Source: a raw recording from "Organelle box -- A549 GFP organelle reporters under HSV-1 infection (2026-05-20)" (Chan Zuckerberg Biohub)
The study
Live A549 human lung adenocarcinoma cells, each well carrying one of eight GFP-tagged organelle markers, are filmed uninfected or with mCherry-tagged herpes simplex virus 1 (HSV-1) at MOI 3.

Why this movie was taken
It is one of 16 fields of the infected well B4 with the VPS35 marker; 9 uninfected fields (well A4) are the comparison. The collection records organelle reporters alongside infection; nobody chose this field for what it shows. Four panels of one field: top left, GFP-VPS35 (retromer / endosomes), a maximum projection that may not span the cells' whole depth; top right, label-free phase reconstructed from brightfield, one plane; bottom left, the virus's mCherry, which fills infected cells, one plane; bottom right, Hoechst (DNA), one plane. Spinning-disk confocal, 0.349 µm per pixel. Eight frames, at 0, 3, 6, 9, 12, 15, 18 and 21 h after virus was added; cells can move, divide or detach unseen between frames. Fluorescence is reduced in size, shown at fixed contrast with gamma 0.7, and the brightest parts can saturate. Bleaching, drift and focus are not corrected. Fields of one well may overlap and are not independent replicates.

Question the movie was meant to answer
Over 21 h after virus addition, do the VPS35 signal, cell shape, viral mCherry and nuclear DNA stain change, and if so when and in which cells?

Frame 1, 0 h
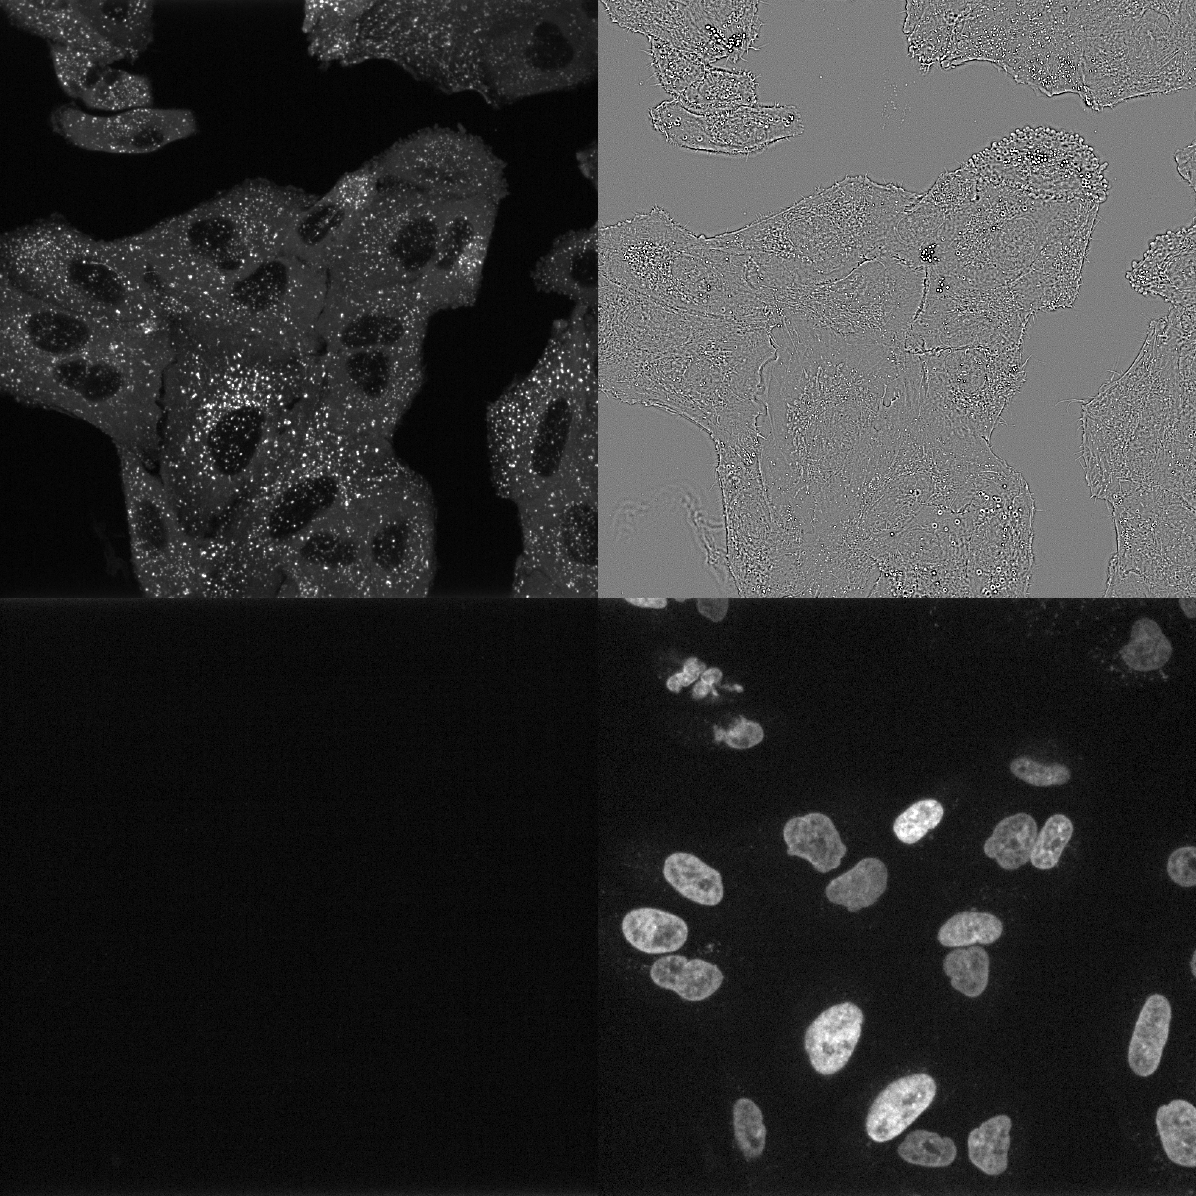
These A549 lung epithelial cells are running normal endosomal sorting, with no sign yet that any virus is expressing its genes. VPS35 is the core of retromer, which cycles between the cytosol and endosome membranes, where it sorts receptors into carriers bound for the trans-Golgi network or plasma membrane. Both pools show here: GFP-VPS35 forms many separate puncta, probably endosomes, over a fainter cytosolic haze that stops at the nuclei. One large cell in the central island carries especially bright puncta crowded around its nucleus, so marker level and endosome arrangement already differ between cells.

The cells lie flat in islands with thin spread edges and tight contacts, so adhesion and cytoskeleton look intact. Most nuclei are smooth ovals with textured chromatin and darker patches that are probably nucleoli. Two cells at the upper left already have lobed or fragmented nuclei, a defect too early to blame on HSV-1.

The experiment asks how infection changes this state. In other work, HSV-1 delivers its DNA to the nucleus, builds replication compartments that displace host chromatin, and uses host membrane traffic to envelope new virions. The mCherry signal is at background, as expected before viral expression; it cannot show which cells have taken up particles.

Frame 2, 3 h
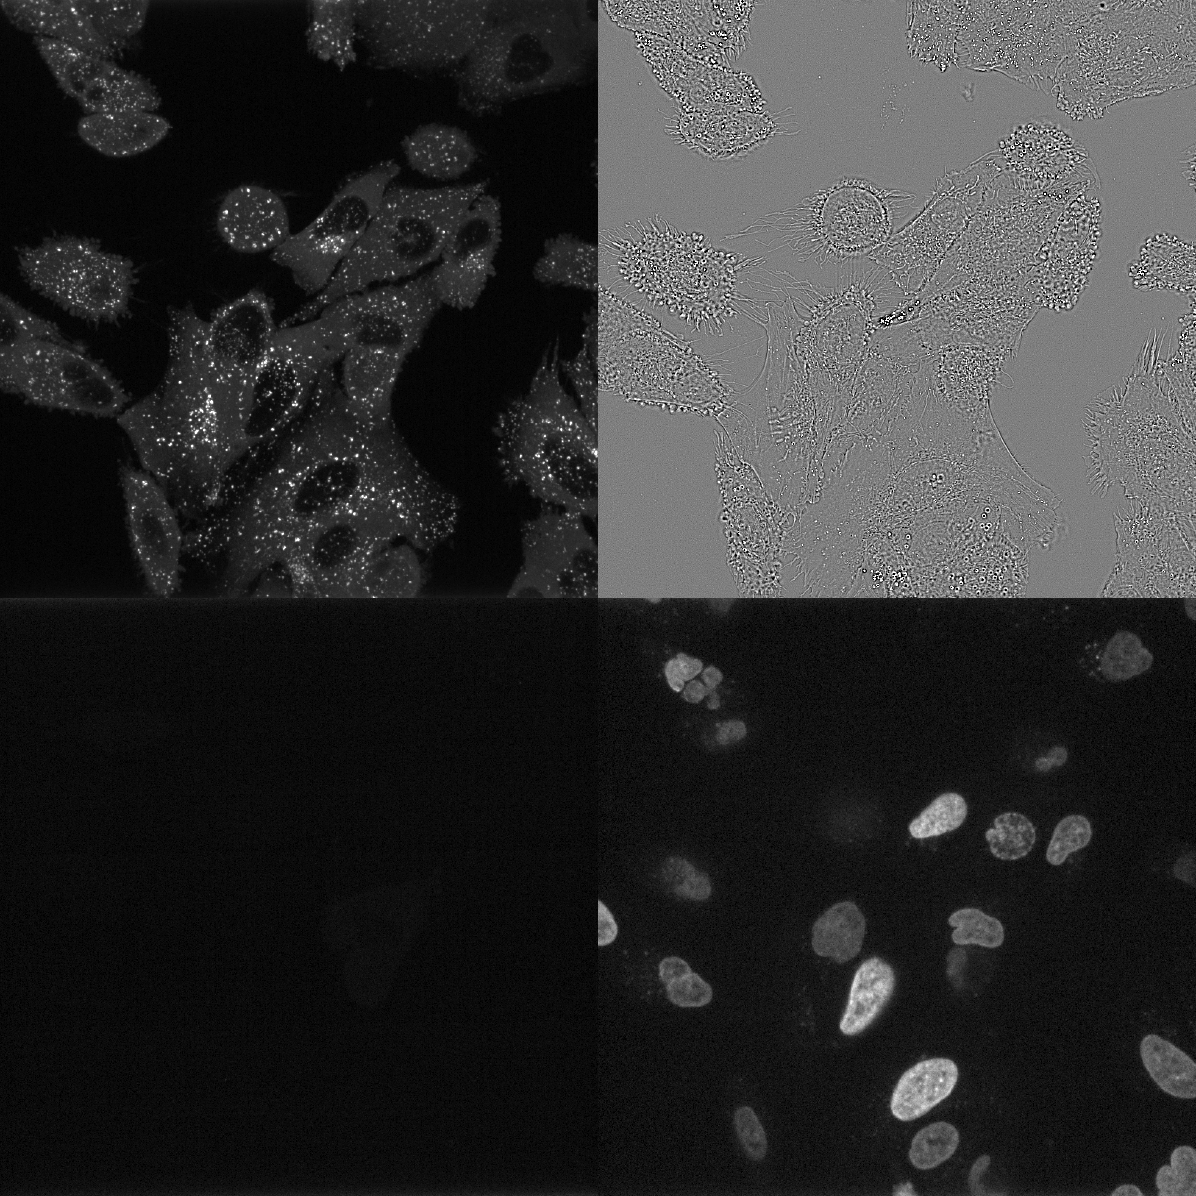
The epithelial sheet is coming apart while viral expression is only starting. The left side of the central island has split, and cells there have pulled in and thickened, leaving retraction fibres still stuck to the substrate; cells cover about a fifth less of the field than at 0 h. One cell is now a sphere; its nucleus lies out of the Hoechst plane, so mitotic rounding cannot be excluded. Loss of adhesion and actomyosin contraction probably drive this. Uninfected fields spread over the same three hours, which points to infection rather than time in culture, although handling could still differ between wells. It is early: HSV-1 changed the shape of HeLa cells only from 8-10 h in other work (PMC6249643).

mCherry is barely above background in a still-spread binucleate cell, or tight pair, of the right-central island, and fainter still in a compact cell at the upper left. The sphere is not detectably positive, so rounding does not track the reporter, although earlier viral proteins could act before mCherry accumulates. Nearby, one nucleus has become round with chromatin in clumps; this could be early prophase or viral reorganisation.

VPS35 puncta persist, so retromer remains on membranes. The coarse cluster that sat over the large central nucleus now lies apart from it, where a neighbour with a dimmer nucleus overlaps or abuts, so which cell owns it is unclear.

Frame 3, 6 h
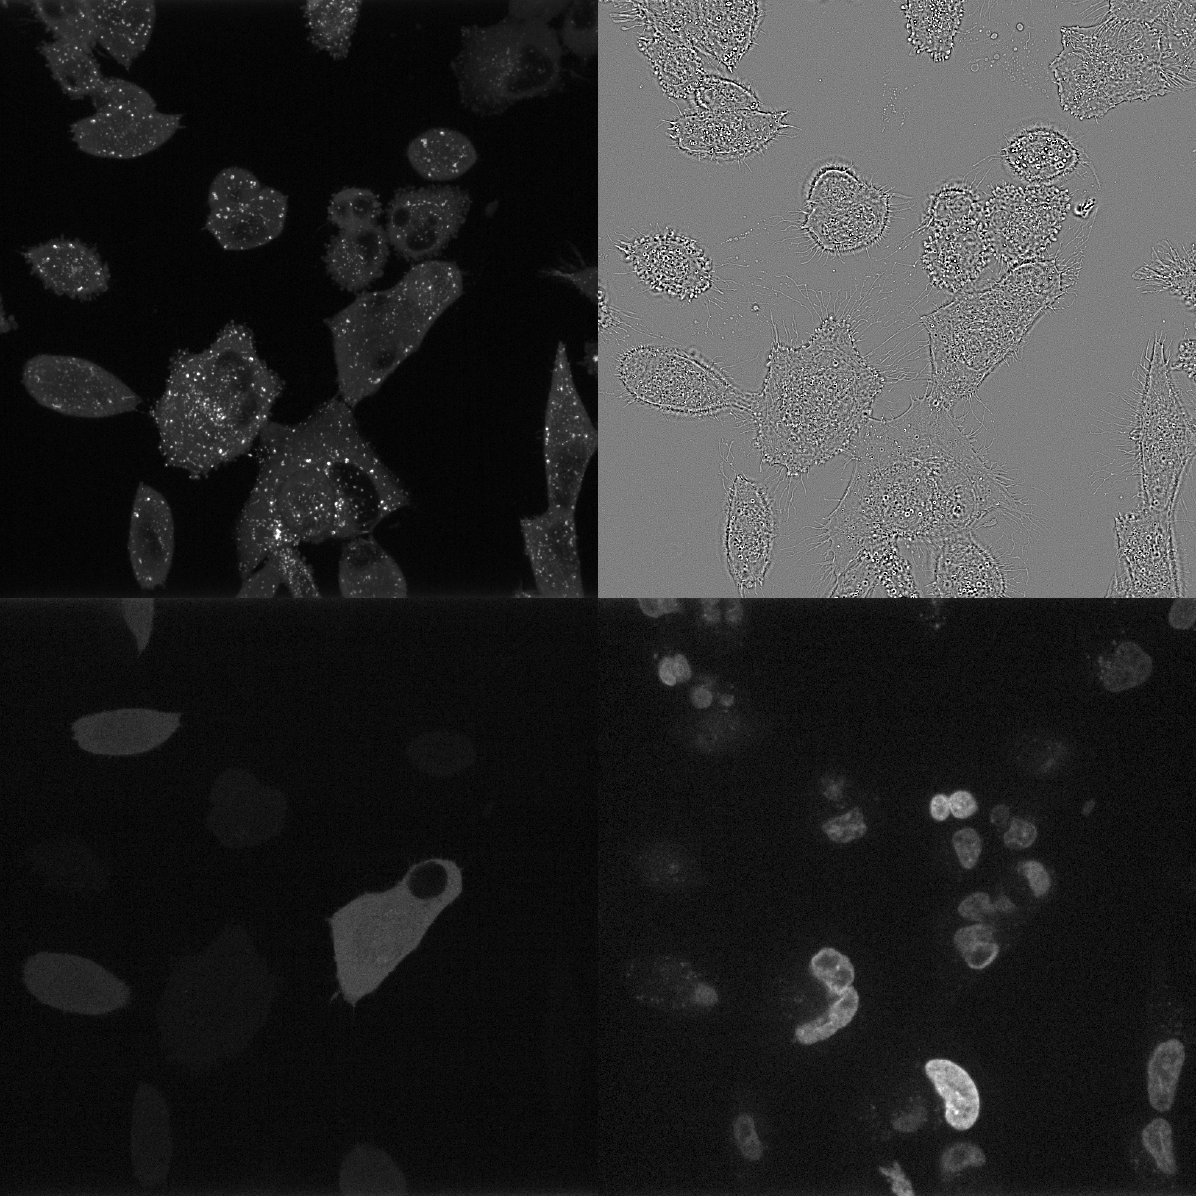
The first cells have now moved into clear viral expression, while the epithelium has broken up into separate, contracted cells. mCherry is brightest in the right-central cell that was barely positive at 3 h, clear in three cells toward the left and faint in several others; about half of the cell area is still at background. At one MOI the infection programme therefore advances unevenly, probably reflecting entry time and genomes received.

Shape and reporter still do not match. Neighbours above the brightest cell have shrunk and carry small, lobed or multiple nuclear profiles with no mCherry above background. Early viral effects could explain the shrinkage, but lobed nuclei were present before infection.

A contracted cell rich in VPS35 puncta now lies where the bright cell was; I call it the bright-VPS35 cell, though it shows two joined nuclear lobes where that cell had one oval nucleus, so its identity is uncertain. DNA borders dark interiors, most plainly in its upper lobe, fitting chromatin displaced by replication compartments, although mCherry is faint. The brightest mCherry cell surrounds a round void containing VPS35 puncta and DNA at one side. Its own nuclei lie elsewhere, so the void is probably an engulfed or overlapping neighbour.

VPS35 puncta persist even in mCherry-positive cells, so retromer has not been wholesale released from membranes, but they stand out less from the cytosol than at 3 h.

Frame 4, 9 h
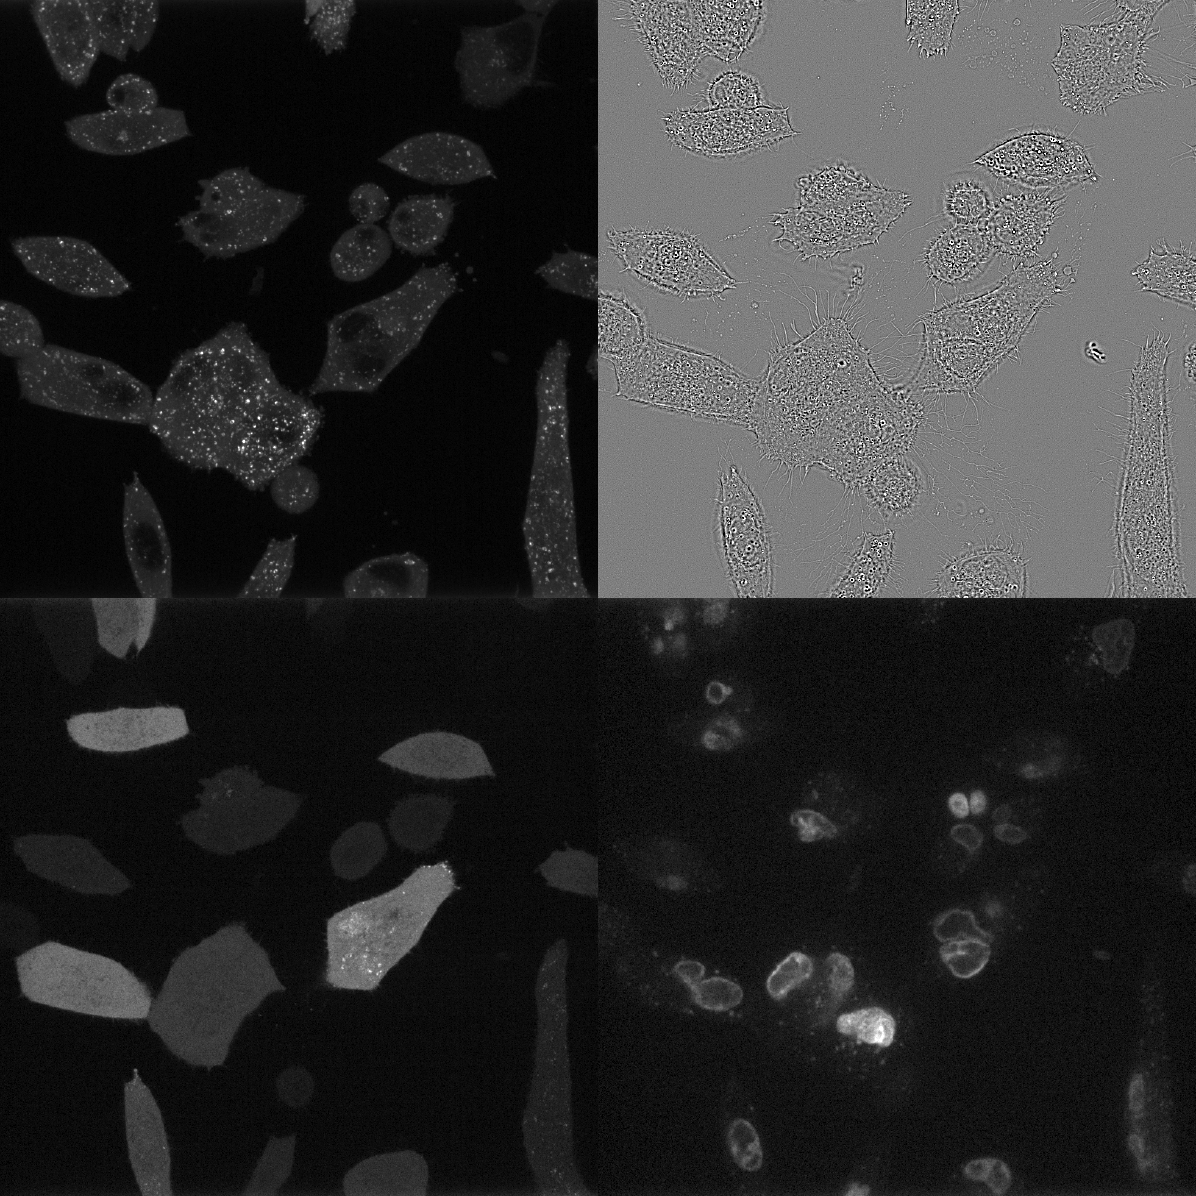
Infection has now spread to viral gene expression in most cells, and their nuclei are being rebuilt. mCherry is brighter in nearly every cell positive at 6 h. In the brightest cell, the left binucleate cell and the bright-VPS35 cell, DNA forms thin rims around dark interiors, consistent with replication compartments pushing host chromatin outward.

The brightest cell now carries mCherry puncta over and beside its nuclei as well as diffuse signal, perhaps aggregates or lysosomal reporter. Its 6 h void has gone and mCherry covers both its nuclei, so the void was not one of them; the neighbour has left or been taken in.

Contraction is not one-way: several rounded cells have flattened into spindles while mCherry rose. Conversely, the large spread cell below the bright-VPS35 cell appears to have shrunk against it, with a compact, bright nucleus and no clear mCherry. A small round mCherry-negative cell retains two dense DNA bodies, possibly apoptotic.

VPS35 puncta persist but stand out less from the cytosol across the field, including in the brightest mCherry cell. Bleaching alone should not change that contrast, and uninfected fields keep theirs, so less membrane-bound retromer is possible; altered cell thickness is another.

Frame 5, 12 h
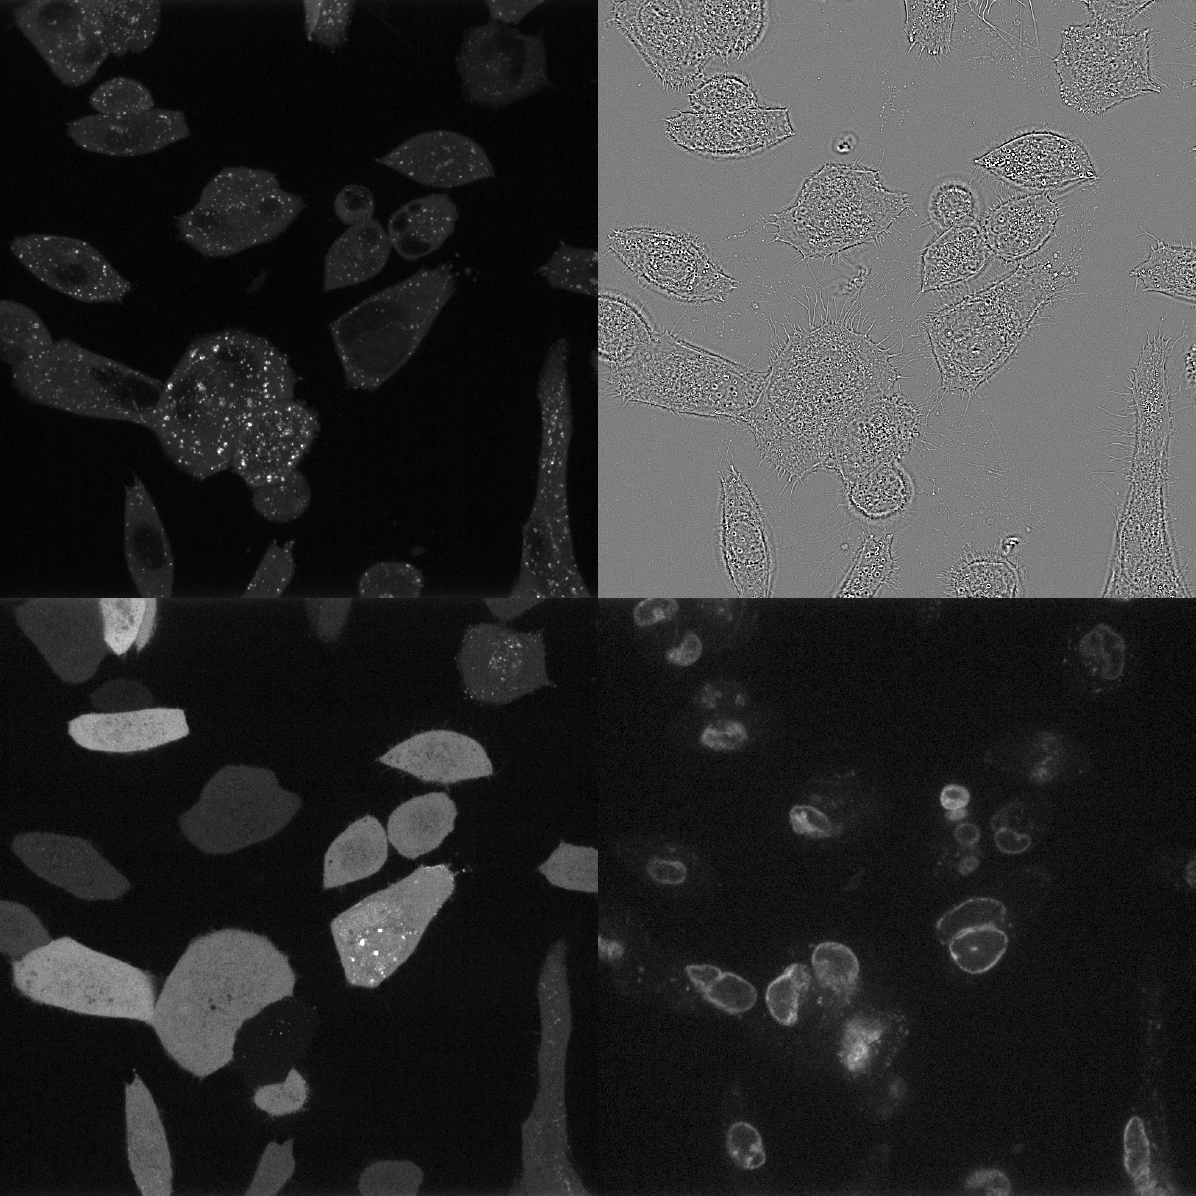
Infection is now catching up in cells that lagged, so viral expression is becoming more widespread without being synchronous. Between 9 and 12 h mCherry climbs steeply in the two small cells above the brightest one, the bright-VPS35 cell and the little round cell beneath it, while the central-upper and left spindle cells rise only a little. Local virus spread could contribute, but slow starts after the original inoculum fit equally well.

Nuclear remodelling advances in the brightest cell and the bright-VPS35 cell: their nuclei look swollen, with DNA in thinner rims, as expected if replication compartments keep expanding.

The compact neighbour of the bright-VPS35 cell stays almost mCherry-negative, yet holds dense VPS35 puncta; some of the crowding earlier credited to the bright cell was probably its. An upper-right cell, negative at 9 h, turns positive with small mCherry puncta clustered over and around its nucleus on weak diffuse signal, and the almost-negative compact neighbour has a few too, so puncta do not require high expression. VPS35 puncta in the brightest mCherry cell fall to about a third of their 9 h density, but stay coarse and bright in the bright-VPS35 cell, so there is no uniform retromer response.

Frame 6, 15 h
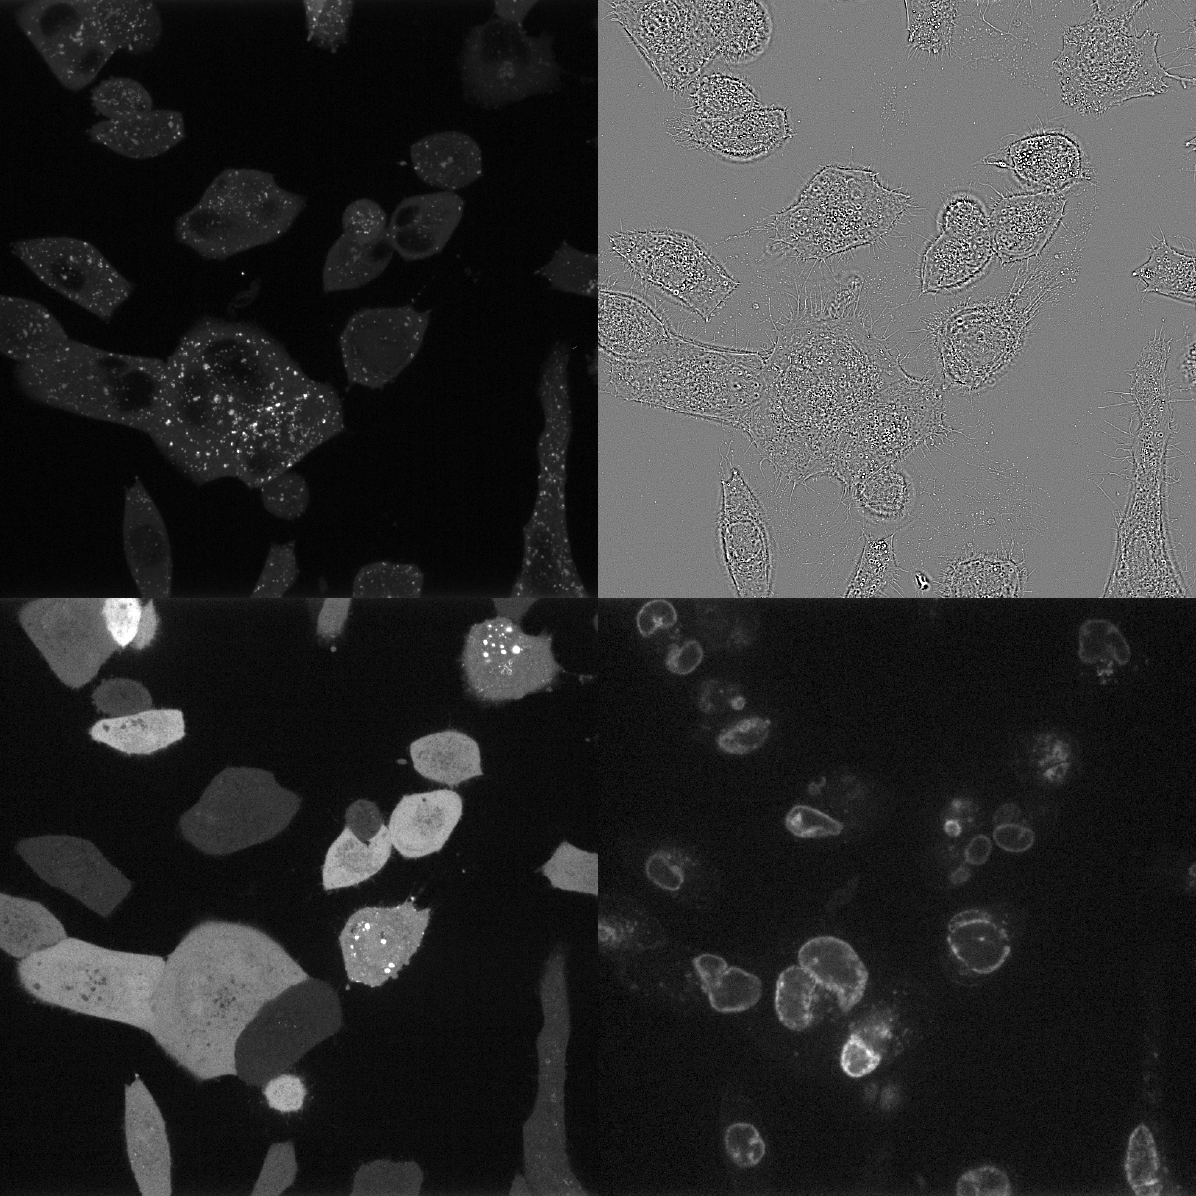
Infection has now reached the last clear holdouts, while cells already expressing strongly diverge in shape. The compact neighbour of the bright-VPS35 cell turns weakly mCherry-positive, spreads again, and shows a compact nucleus with a bright DNA rim. Its sharp mCherry step against the bright-VPS35 cell argues that the two have not fused. The small round cell also becomes positive, so it was still able to make protein and was not yet dead. The central-upper and left spindle cells remain low.

Mature infection does not mean one shape: the cell with the earliest strong mCherry has contracted by about a third, to some 700 µm², with its nuclei apparently overlapping, while the bright-VPS35 cell stays spread and its nuclear lobes swell further. In the upper-right cell, diffuse mCherry more than doubles and large bright bodies form inside the outline of the nucleus. Their place argues against lysosomes or endocytosed material; viral assembly sites or aggregated tagged protein are likelier. In other work some mis-tagged capsid-protein viruses form such nuclear aggregates (PMC3432071), but this virus's tag is not stated.

Several cells gain mCherry-excluding spots near the nucleus, probably vacuoles or swollen endomembranes. VPS35 puncta remain coarse in the bright-VPS35 cell and its neighbour. They are almost absent in the upper-right cell, but its marker was already weak before it made mCherry, so this is not evidence of retromer loss.

